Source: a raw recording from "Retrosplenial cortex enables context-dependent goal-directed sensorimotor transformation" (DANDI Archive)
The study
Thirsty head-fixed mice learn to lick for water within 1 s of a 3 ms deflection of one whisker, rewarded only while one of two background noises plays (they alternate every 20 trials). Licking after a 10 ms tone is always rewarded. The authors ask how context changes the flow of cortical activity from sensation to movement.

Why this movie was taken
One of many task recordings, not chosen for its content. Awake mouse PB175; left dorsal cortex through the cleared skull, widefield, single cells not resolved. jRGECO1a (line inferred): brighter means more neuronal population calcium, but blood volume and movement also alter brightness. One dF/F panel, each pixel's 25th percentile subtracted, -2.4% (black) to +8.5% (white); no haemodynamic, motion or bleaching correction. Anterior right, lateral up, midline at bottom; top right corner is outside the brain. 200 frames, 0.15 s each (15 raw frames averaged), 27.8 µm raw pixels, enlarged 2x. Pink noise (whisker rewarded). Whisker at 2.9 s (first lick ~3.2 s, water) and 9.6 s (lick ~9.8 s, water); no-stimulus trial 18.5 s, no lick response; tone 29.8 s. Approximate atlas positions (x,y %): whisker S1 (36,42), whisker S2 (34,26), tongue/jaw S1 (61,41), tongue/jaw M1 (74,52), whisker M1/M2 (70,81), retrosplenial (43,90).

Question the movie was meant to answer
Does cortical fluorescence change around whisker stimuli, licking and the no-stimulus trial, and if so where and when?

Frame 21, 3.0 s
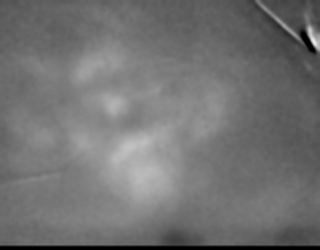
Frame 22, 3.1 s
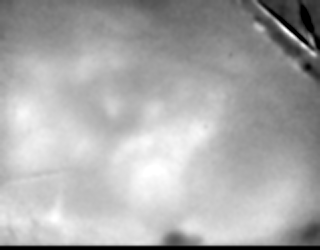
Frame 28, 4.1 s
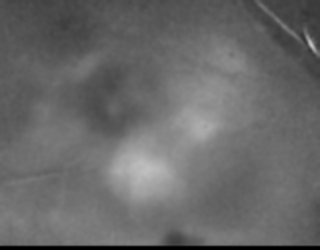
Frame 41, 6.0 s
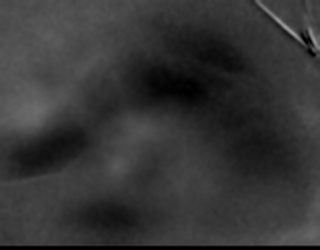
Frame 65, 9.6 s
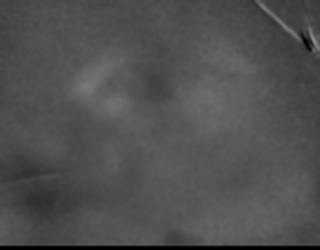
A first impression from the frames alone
The touched-whisker column re-ignites at the same site without a touch. The frames show a compact focus at 3.0 s, just after the deflection. A weaker focus reappears at almost the same place at 2.5, 6.8, 8.4, 9.3, 15.8, 16.2, 17.0, 23.9 and 26.4 s, when no deflection was delivered. A streak toward S2 accompanies several of these (2.5, 6.8, 9.3, 15.8 s). The notes list the spots singly and do not treat them as one recurring unit. Inference: a trained or isolated whisker column may be a privileged site for spontaneous activation, or self-whisking may drive that column more than its neighbours. A fixed optical feature, such as a gap between vessels, could also make the spot stand out whenever the wider signal changes.

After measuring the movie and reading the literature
Trained whisker's brain spot lights up without touch
In a mouse left with only one whisker, the small patch of cortex that answers a touch of that whisker also brightened by itself 14 times in 30 seconds, often together with a partner touch area, which is an expected kind of ongoing activity whose cause (the mouse moving its whisker, or the brain itself) was not tested.

What could not be tested comes first: the clip has no whisker trace, no naive or untrimmed mouse, and no calcium-insensitive recording of this skull. The cause is therefore open.

The event is real. The two touches put the evoked focus at (110,105) and (113,103). Untouched foci sit about 50 µm away. Seven of nine listed times hold; 9.3 s is weak and displaced, 26.4 s barely present. Systematic counting gives 14 untouched runs, one of them at the tone. The spot was on before the clip's first touch, so 're-ignites' overstates the order.

The mouse has one whisker left: all but C2 were trimmed, and C2 carries a metal particle. That makes whisking or contact of this whisker the leading explanation, but it is inferred. Corner motion precedes 5 of 14 events, no more than chance, and is a poor proxy for whisking. Internally generated activity is the main rival.

A vessel gap should multiply its surroundings. Instead spot minus surround shares about 13% of its variance with the surround. With surround regressed out, the spot follows a distant S2 site, r = 0.53, above 517 of 517 other seeds, and 0.54 without motion frames. The same site gives 510 of 522 in this mouse's other movie and 499 of 517 in PB177. At event peaks S2 is in its top quartile in 9 of 14, 10 of 14 and 9 of 18. In tdTomato there are no events, but that is another mouse.

Evidence against is substantial. The S2 site was not chosen blind: seven pixels away, where main's own touches peaked, r falls to 0.23, and to -0.17 in the same mouse's other movie. The lateral streak partners the spot only in PB175. PB185 is unexceptional, and PB178 shows 0 of 6 events with S2. In both positive replicates some neighbour recurs more than the touch site, and in main two sites in the wider field do as well. The claim is thus: in 3 movies from 2 of 4 calcium mice, the touch site is also a frequent site of ongoing activity. It is not shown to be privileged.

Frame averaging and baseline subtraction cannot place transient foci at one site; F0 division could only act as fixed gain.

The source reports area-level spontaneous wS1-wS2 coupling; no passage found describes these single events. Spontaneous motifs resembling the C2-evoked response are published, in quiet wakefulness too (PMC7026117). What is left is a column-sized case in single-whisker trained mice: a new case of a known kind.

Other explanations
The first two are ways the 75% could arise; the rest share the remainder. (1) Whisking or contact of the sole intact whisker, about 45%: for, trimming and particle; 5 of 14 events follow corner motion; against, 5 of 14 is chance level and coupling survives motion removal, but corner motion is a poor whisking proxy. (2) Internally generated S1-S2 activity, about 30%: for, events without corner motion (9 of 14); no test separates it from (1). (3) Fixed optical gain (vessel gap or low F0) as main cause, about 12%: for, spot-on-surround slope 1.14-1.15, and the tdTomato animal is another mouse so cannot exclude it; against, spot-minus-surround correlates only 0.36 with surround (about 13% of variance), is below -0.3 in 37 frames, and the residual follows a remote site. (4) Haemodynamics or motion, about 5%: against, subsecond focal events, none in tdTomato (0 runs); no haemodynamic correction exists here. (5) Generic barrel-field patchiness noticed because the site was known, about 8%: for, other sites recur as often in the wider field and neighbours exceed it in both replicates, PB178 and PB185 unexceptional; against, top of its neighbourhood in main. A training- or trimming-made privileged column is a further claim on top of (1) or (2), untested.

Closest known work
Nearest: PMC7026117 (opened in part): voltage-dye imaging in mice; spontaneous activity matched to C2-whisker and limb evoked templates, so 'spontaneous sensory motifs', under anaesthesia and in quiet wakefulness. Same: untouched activity resembles the C2-evoked pattern. Differs: no task, trimming or training described in the passages read; hemisphere-scale template. Left as new: single calcium events about one column wide at the touch site, in 2 trained single-whisker mice. PMC5174115 (opened in part): review; slow-wave activity resembles sensory-evoked maps (citing Mohajerani 2013, not opened). PMC10860602 (opened in part): whisking-related activity in wS1, phase tuning attributed to sensory reafference; not an imaged spot. PMC13313688 (source, opened in part): area-level spontaneous wS1-wS2 coupling. PMC8660016 (abstract only): whisking-related POm activity persists after facial paralysis. PMC8285666 (abstract only): evoked widefield in a whisker-to-lick task.

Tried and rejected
Fixed optical gain as the full account: unlikely, not excluded. Motion as the full account: coupling unchanged without motion frames; 5 of 14 events after corner motion is chance. Lateral streak as a general partner: rejected, PB175 only. S2-seed back-mapping as proof of column specificity: failed, not used. S2 site at (114,64): weaker in main, absent or negative in the same mouse's other movie, which limits the partner claim. Plain seed correlation in tdTomato: diffuse structure, no focus. Processing: averaging 15 raw frames can merge or blur events but cannot place them repeatedly at the touch site; subtracting one 25th-percentile value per pixel is constant in time and cannot make transient foci; dividing by F0 could act as a fixed gain, tested above; clipping at the display limits is rare; the half-minute excerpt was cut around trials and limits any rate estimate (inference, with).

